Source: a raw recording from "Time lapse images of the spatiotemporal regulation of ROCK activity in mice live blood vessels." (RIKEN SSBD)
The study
Subcutaneous arterioles of living mice were imaged by two-photon microscopy before and after focal laser ablation. Mice carried FRET biosensors for ROCK, ERK or PKA, or a smooth-muscle calcium sensor; some received fasudil, hexamethonium, atropine or PBS.

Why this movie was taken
It is one of several ROCK-sensor recordings under hexamethonium (ganglionic nicotinic receptor blocker, presumably given beforehand; dose unknown), alongside control, PBS and fasudil recordings. Top: grey, total sensor fluorescence (structure, not activity). Bottom: FRET/CFP ratio over its baseline median, blue 0.8, green 1.05, red 1.3 (higher = more ROCK activity), dimmed where signal is weak, grey where saturated. Channel identities are inferred. One optical plane, 145 x 36 µm, 0.284 µm/pixel; 37 frames, 5.01 s apart, 0 to 180 s. Frames 1-10 are baseline; 11-12 are black. Ablation, inferred to fall in this pause, was not imaged; imaging resumes at frame 13 (60 s). Saved target: 52% across, 29% down. The sensor is not specific to smooth muscle. Ratios are uncalibrated, can drift and are unreliable in burned tissue and flowing blood; focus or position shifts are uncorrected.

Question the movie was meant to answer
With ganglionic transmission blocked, do the arteriole's shape and ROCK sensor ratio differ before and after focal ablation, and if so where and when?

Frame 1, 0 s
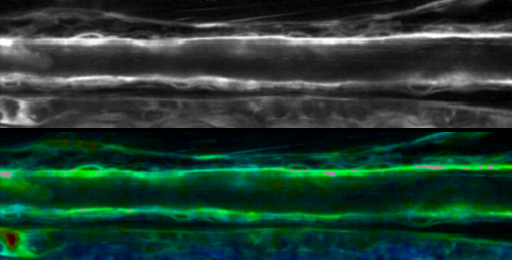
This is a small subcutaneous arteriole in a living mouse, cut lengthwise by the optical plane so that its two walls run as bright bands on either side of a dim lumen roughly 10 µm wide. Endothelium lines such a vessel and smooth muscle wraps around it. The sensor is not cell-specific, so the wall signal probably mixes both. The looped outlines on the outer wall are probably cell bodies whose nuclei exclude the sensor. A dim compartment alongside, cut off by the field edge, may be a companion venule. At one end of the arteriole a faint, blunt-tipped haze reaches into the lumen, perhaps out-of-focus wall or the mouth of a branch.

In arterioles generally, calcium drives myosin phosphorylation and contraction, while RhoA-activated ROCK inhibits myosin phosphatase and so sustains tone (PMC12650322). Sympathetic nerves normally add to that tone. Hexamethonium should block the ganglionic relay, leaving myogenic, endothelial and locally released signals, and perhaps transmitter from injured nerve endings. The coming ablation therefore asks whether a wound can change ROCK activity and calibre without ganglionic drive.

For now the arteriole is open and fairly even in calibre, with no focal constriction. Its walls sit near the baseline ratio, as the normalisation dictates, so this says nothing about absolute ROCK activity. Saturated stretches, mainly along one wall, cannot be read, and the isolated high-ratio spot beside the vessel lies outside the arteriole wall.

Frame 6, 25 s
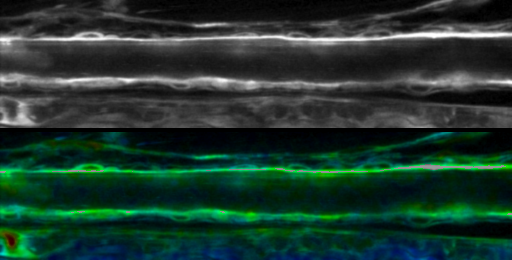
The arteriole holds a steady baseline: over 25 s its smooth muscle sustains the calibre without focal constriction or progressive dilation, and the wall's ROCK ratio shows no travelling or lasting change. With ganglionic drive presumably blocked, this suggests that residual myogenic and endothelial control keeps tone balanced, although without an untreated comparison the drug's effect cannot be judged.

The inner edge of the more saturated wall looks broad at 0 and 10 s but thin in the frames between and at 25 s, so the seemingly wider lumen now is not evidence of relaxation. Pulse, breathing or slight focus shifts, sampled only every 5 s, probably move the curved wall through the plane. Short streaks that come and go in the lumen fit flowing blood, so the vessel is probably perfused.

A faint body outside the vessel, visible from about 15 s, could be a migrating cell or tissue shifting into focus. This back-and-forth sets the variation any wound response must exceed.

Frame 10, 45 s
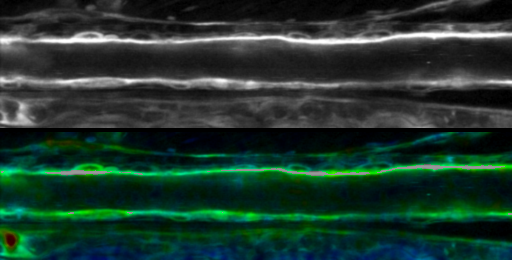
The arteriole reaches the end of its baseline with tone still balanced. Between 30 and 45 s its smooth muscle holds an almost constant calibre, and the readable wall stays near its baseline ROCK ratio, with no focal rise or spreading wave. This fits steady contractile tone maintained locally without ganglionic drive, though contraction itself is not measured here.

The more saturated wall broadens abruptly between 25 and 30 s and then stays broad, while the opposite wall looks thinner only at 30 s. A constriction should narrow the vessel progressively from both sides, so the plane has more likely caught a different part of the curved wall. The saturation that grows with it hides the ratio there.

Brief streaks and specks in the lumen still suggest perfusion. At 45 s several faint bodies appear outside the vessel as a neighbouring strand changes, which favours tissue shifting through focus over the migrating cell suggested earlier.

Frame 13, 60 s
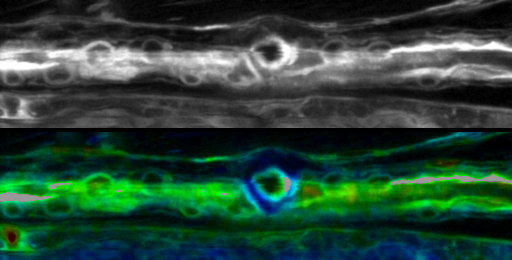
The arteriole has constricted hard across the unimaged pause, so focal injury can still narrow it under presumed ganglionic blockade. At the wound, a dark core with a bright rim now sits inward of the targeted wall. Both walls have moved inward along the whole visible length. The lumen is down to about 4 µm toward one end, from about 10 to 11 µm, a slit toward the other, and lost from this plane between, where the section probably grazes the folded wall. Nuclear outlines have changed from flat to round and bulging, as expected when smooth muscle shortens, while the neighbouring vessel's edge barely moved, arguing against focus shift alone.

Injury-driven calcium entry, depolarisation spreading through gap junctions, or transmitter from damaged nerve endings could explain such fast, extended contraction; in rat mesenteric arteries, gap junctions can carry constriction at about 3 mm/s (PMC6169741).

The ROCK ratio is modestly raised. Across the flank that keeps the wider lumen, readable wall reads about 4% above baseline, against roughly 1% of baseline variation, with a stronger patch beside the wound; the other flank rises by about 1-3%. The neighbouring vessel does not change, so this is not a whole-field shift. ROCK may already be somewhat more active, but newly sampled, brighter wall could give the same change. The low-ratio halo is probably burned tissue, not reliable ROCK inactivation.

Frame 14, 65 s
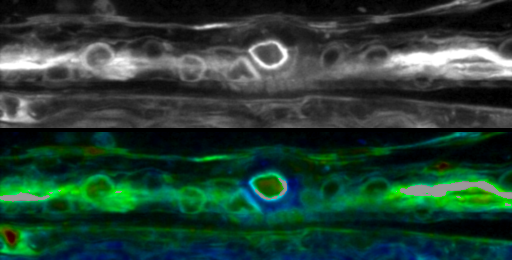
The arteriole is still constricting, so the contraction seen at 60 s was not yet complete. Toward one end the two bright inner walls converge over 5 s until the lumen is only a thin slit, and toward the other the remaining slit has all but closed. The outer boundary there and the neighbouring vessel's edge hold still, which favours contraction within the wall over drift, although the central section still lacks a readable lumen. Several nuclear outlines become rounder or shift inward, probably because shortening smooth muscle bunches them, with some contribution from a changed plane.

The ROCK ratio does not climb with this further narrowing. The modest rise along the flank falls back close to baseline, the strong patch beside the wound is gone, and the wall nearest the wound on that side now reads about 5% low. The wall section in that flank has changed greatly within these 5 s, however, so the earlier signal may have left the plane rather than switched off. Calcium-driven contraction could be leading, but spreading saturation hides the most crowded wall. The wound core now has a sharp, closed rim, perhaps around a cavity or a damaged cell; its altered ratio cannot be trusted.

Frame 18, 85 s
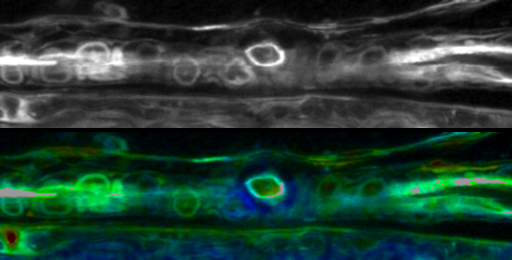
The arteriole is no longer narrowing everywhere: toward one end its lumen seems to be reopening, while the other end remains closed and the centre shows no readable lumen. In the reopening part, the two walls separate progressively from about 70 s, and the gap of a few micrometres lengthens toward the wound. The neighbouring vessel's edge stays still, favouring local smooth muscle relaxation or pressure pushing the walls apart. The slit at 65 s was therefore probably near maximal narrowing there. Nuclei coming into view at the closed end from 75 s, however, show that new wall is also being sampled.

The reopening wall loses saturation, and its readable parts drift slightly lower in ratio, so there is no sign of ROCK taking over to sustain contraction there. The tissue outside the muscle behaves differently. A dim strip along the outer margin climbs to about 8-9% above its baseline by 75-80 s, and thin strands near the wound and beside the other end rise too, while the neighbouring vessel stays flat. Adventitial cells may therefore be responding to the injury, although their signal is weak, their identity is unknown and some may be newly in plane. The wound's low-ratio halo persists, and the angular body beside it has rounded by 85 s, perhaps an injured cell.

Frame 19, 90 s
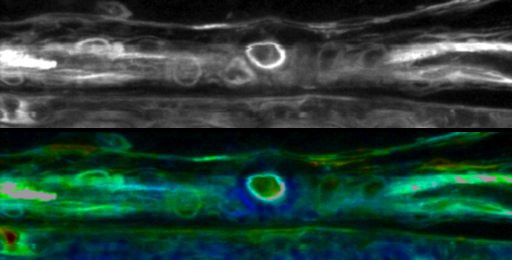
The closed end of the arteriole now seems to be reopening too, so relaxation is probably no longer confined to the opposite end. Within 5 s its crowded centre gives way to two thin inner walls with a dim gap of about 4 µm between them. Round nuclei flatten or drop out of view, as expected if smooth muscle lengthens and the wall unfolds. The neighbouring vessel's edge stays put, but so abrupt a change may also include a shift to a deeper section of the curved wall. Calcium falling after the injury stimulus, with blood pressure pushing the walls apart, could drive this.

A blunt saturated mass still occupies part of that end. Its tip lies where the lumen's faint haze ended before the injury, so it is probably that pre-existing structure, now brighter because the vessel wall around it is gathered up; flow cannot be judged. The readable wall nearby reads slightly lower than at 85 s, again without a ROCK rise, though different wall is being sampled, while the outer strands keep their raised ratio. The opposite end widens further. The body beside the wound is angular again, so its rounding at 85 s was not a lasting injury response.

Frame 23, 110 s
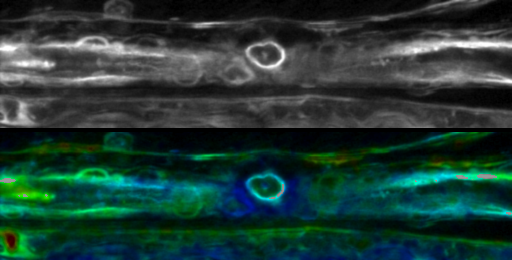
The arteriole keeps relaxing, mostly gradually, and its smooth muscle still shows no late ROCK rise. At the formerly closed end, the two inner walls become clearer and sit farther apart by 110 s, leaving dim lumen on both sides of the central mass. The mass fades below saturation while its blunt tip stays in place for 20 s, as expected of a fixed structure losing the gathered wall around it. At the other end the lumen widens further, by nearly 2 µm in 20 s, to about 6-7 µm.

The walls dim, and the readable ratio in the flanks beside the wound falls to about 6-8% below baseline, whereas the far part of the later-opening end stays near baseline. The neighbouring vessel does not drift, so this is local to the arteriole. Falling ROCK activity during relaxation would fit, but so would thinner or newly sampled wall. The outer strands remain raised, so only the muscle wall shows this fall.

Small specks gather at the lumen's tapered tip nearest the wound from about 100 s, perhaps blood cells, platelets or debris held where the vessel remains narrow, and a rounded body visible in the open lumen only at 100 s suggests blood is moving again.

The wound core darkens inside by 95 s within a still-closed rim, and its low-ratio halo persists. The centre still shows no clear lumen, so recovery there remains unproven.

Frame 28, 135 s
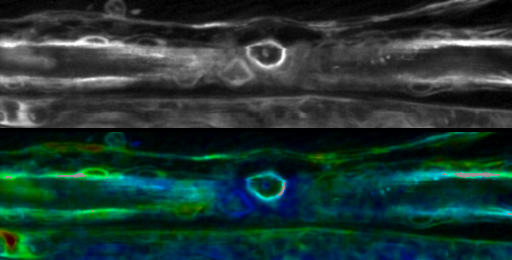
The arteriole's smooth muscle has relaxed far enough to restore most of its baseline calibre away from the wound, without a late ROCK rise. At the formerly closed end, the lumen clears gradually and then more sharply between 130 and 135 s, leaving two thin, straight walls and roughly nine-tenths of the baseline width. At the other end, which opened first, the lumen is about three-quarters of baseline, its walls are more parallel and a nucleus in one wall looks longer and flatter, as expected if muscle is lengthening. On that side a narrower lumen, about 4 µm wide, is now readable to within about 20 µm of the wound centre. On the other side, a round nucleus near the wound in mid-vessel now shows only as a cup on the wall, so part of the final step is probably a changed plane.

The central mass fades to the same faint, blunt-tipped haze that lay there before injury, which supports a pre-existing structure rather than a clot. Bodies that appear in the open lumen for single frames, and a bright streak at 130 s, suggest that blood is moving, while specks persist near the taper. Readable wall stays near baseline only at the far part of the later-opening end and reads about 6-10% low elsewhere, so contraction here seems to end without detectable ROCK-sustained tone. Thickened or folded wall still obscures the lumen at the wound itself.

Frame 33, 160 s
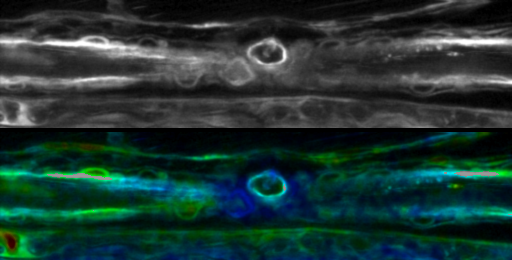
The arteriole has settled into a new steady state: its smooth muscle has largely finished relaxing. From 135 to 160 s both ends hold roughly 80-90% of their baseline calibre, with a little further widening at the end that opened first and no renewed constriction. The contraction was therefore transient, and presumably locally regulated tone again balances blood pressure. Recovery grades toward the wound: a lumen of about 3-6 µm can be followed to about 20 µm from the wound centre on one side, but not so near on the other, and none is readable at the wound itself. Persistent local narrowing, swelling or an off-centre plane could each explain that.

The readable wall stays at or below its baseline ROCK ratio, again with no delayed rise, although saturation still hides parts of one wall. The outer strand near the wound still reads above its baseline, while the outer strip along the first-opening end has returned to it. The low-ratio halo around the wound persists, as expected of burned tissue rather than a reversible signalling change.

Faint streaks come and go in the reopened lumen, including its narrowed part near the wound, hinting at some flow, while specks near the taper stay clustered by the wall, perhaps adherent cells or debris. The hazy mass keeps its pre-injury shape and place.

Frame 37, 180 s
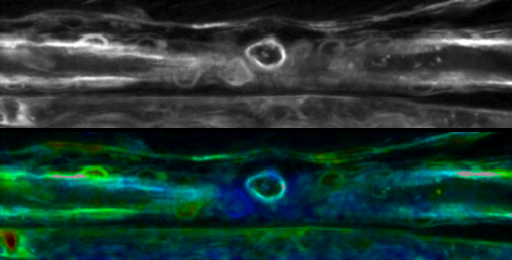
The arteriole ends the recording dilated again. Its smooth muscle holds most of the baseline calibre at both ends, with no second constriction. Beside the wound the narrowed stretch is still not fully recovered.

Material now collects in that narrowed stretch. A compact body appears beside the wound at about 165-170 s and creeps away from it by only a few micrometres, and by 180 s a hazy mass roughly 10 µm across surrounds it and fills lumen that was readable at 160 s. Farther along, a compact body appears in mid-lumen by 170 s, and one stays almost in place from 175 to 180 s, where brisk flow would sweep it away or smear it. Flow is therefore probably sluggish there. The bodies could be slowed leukocytes, platelet clumps or debris, and the haze could be an early plug or wall shifting into the plane. The specks along the wall remain fixed, as if adherent.

The readable muscle wall shows no lasting, spreading ROCK rise. Ratios edge up by only 1-2% toward both ends in the last frames, with the plane shifting, and much of the wall beside the wound remains below baseline. The outer strand near the wound still reads above its own baseline, so any lasting rise lies outside the muscle.

Injury can therefore trigger transient constriction under presumed ganglionic blockade, without detectable sustained ROCK activation in the muscle. Early activation during the unimaged pause or in saturated wall remains possible, and only the control recordings could show hexamethonium's contribution.

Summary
An arteriole sets its calibre through smooth muscle tone: calcium drives contraction, ROCK can sustain it by inhibiting myosin phosphatase, and blood pressure opposes it. With ganglionic drive presumably blocked, this vessel held a steady lumen about 10 µm wide from 0 to 45 s, so local control probably sufficed.

By 60 s, after the unimaged ablation, the wall had moved inward along the visible length and its nuclei had rounded. Narrowing continued at 65 s. One end reopened progressively from about 70 s; the other stayed closed until about 90 s. By 135-160 s the ends had regained roughly 75-90% of their baseline calibre, which they largely kept to 180 s. Focus changes exaggerated some steps. Injury-driven calcium entry, spreading depolarisation or transmitter from damaged nerve endings could have triggered the contraction; none was measured.

Recovery graded toward the wound, where no lumen became readable. In the muscle wall, the ROCK ratio was about 4% above baseline along one flank at 60 s, higher in a patch beside the wound, then fell to 6-10% below baseline beside the wound as the vessel relaxed. Tissue outside the muscle did the opposite: its ratio rose.

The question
The movie answers partly. Shape clearly differs: compare 0–45 s with 60–65 s for constriction along the vessel, then 70–135 s for recovery toward both ends. Recovery at the wound remains unproven.

ROCK is less clear. The 60 s rise along one flank lasted one frame, and the wall in plane there changed greatly by 65 s. From then on, readable muscle wall shows no lasting or spreading rise and ends low beside the wound, grading toward baseline at the end that reopened later. The neighbouring vessel stays flat, so this is not whole-field drift; reduced ROCK activity, photodamage, thinner wall or a new plane could explain it. Saturation and the unimaged pause could hide early activation. Outside the muscle, dim strands rose by about 8-10% by 75-110 s; the strip along one end returned to baseline by about 170 s, while strands near the wound and beside the other end stayed above theirs at 180 s.

One control, one PBS and one fasudil recording also constrict after their pauses and at least partly reopen, so this response is not peculiar to hexamethonium. In the fasudil recording the ratio nevertheless rises in wall and outer tissue, so a rise alone does not prove ROCK activity. Single vessels with different pauses cannot measure what hexamethonium changed.

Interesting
First, the two ends relaxed about 20 s apart. Muscle coupling, pressure or distance from a branch might differ; a plane change could contribute to the later step, although the neighbouring tissue hardly changed. Confidence is moderate. Volumetric calcium imaging with flow direction, with and without gap-junction blockade, would test this.

Second, muscle and outer tissue diverged in sensor ratio after injury. Adventitial cells may respond to the wound, but the signal is dim and the cells unidentified. Confidence is moderate for the rise, low for ROCK as its cause. Cell-type labels and a phosphorylation-dead sensor would test it.

Third, a segment of roughly 50-60 µm around the wound lacks a readable lumen at 180 s, although its outer boundary lies near its baseline position. Wall swelling, persistent local contraction or an off-centre section could explain it. Specks stay fixed beside the taper from about 100 s, and from 165 to 180 s a body and then a haze fill part of the narrowed lumen, possibly platelets or leukocytes beginning a plug; confidence is low to moderate. Intravascular dye, platelet and leukocyte labels and z-stacks over many minutes would separate these. The hazy mass at the opposite end already lay there at 0 s, so it is probably a pre-existing wall or branch feature.

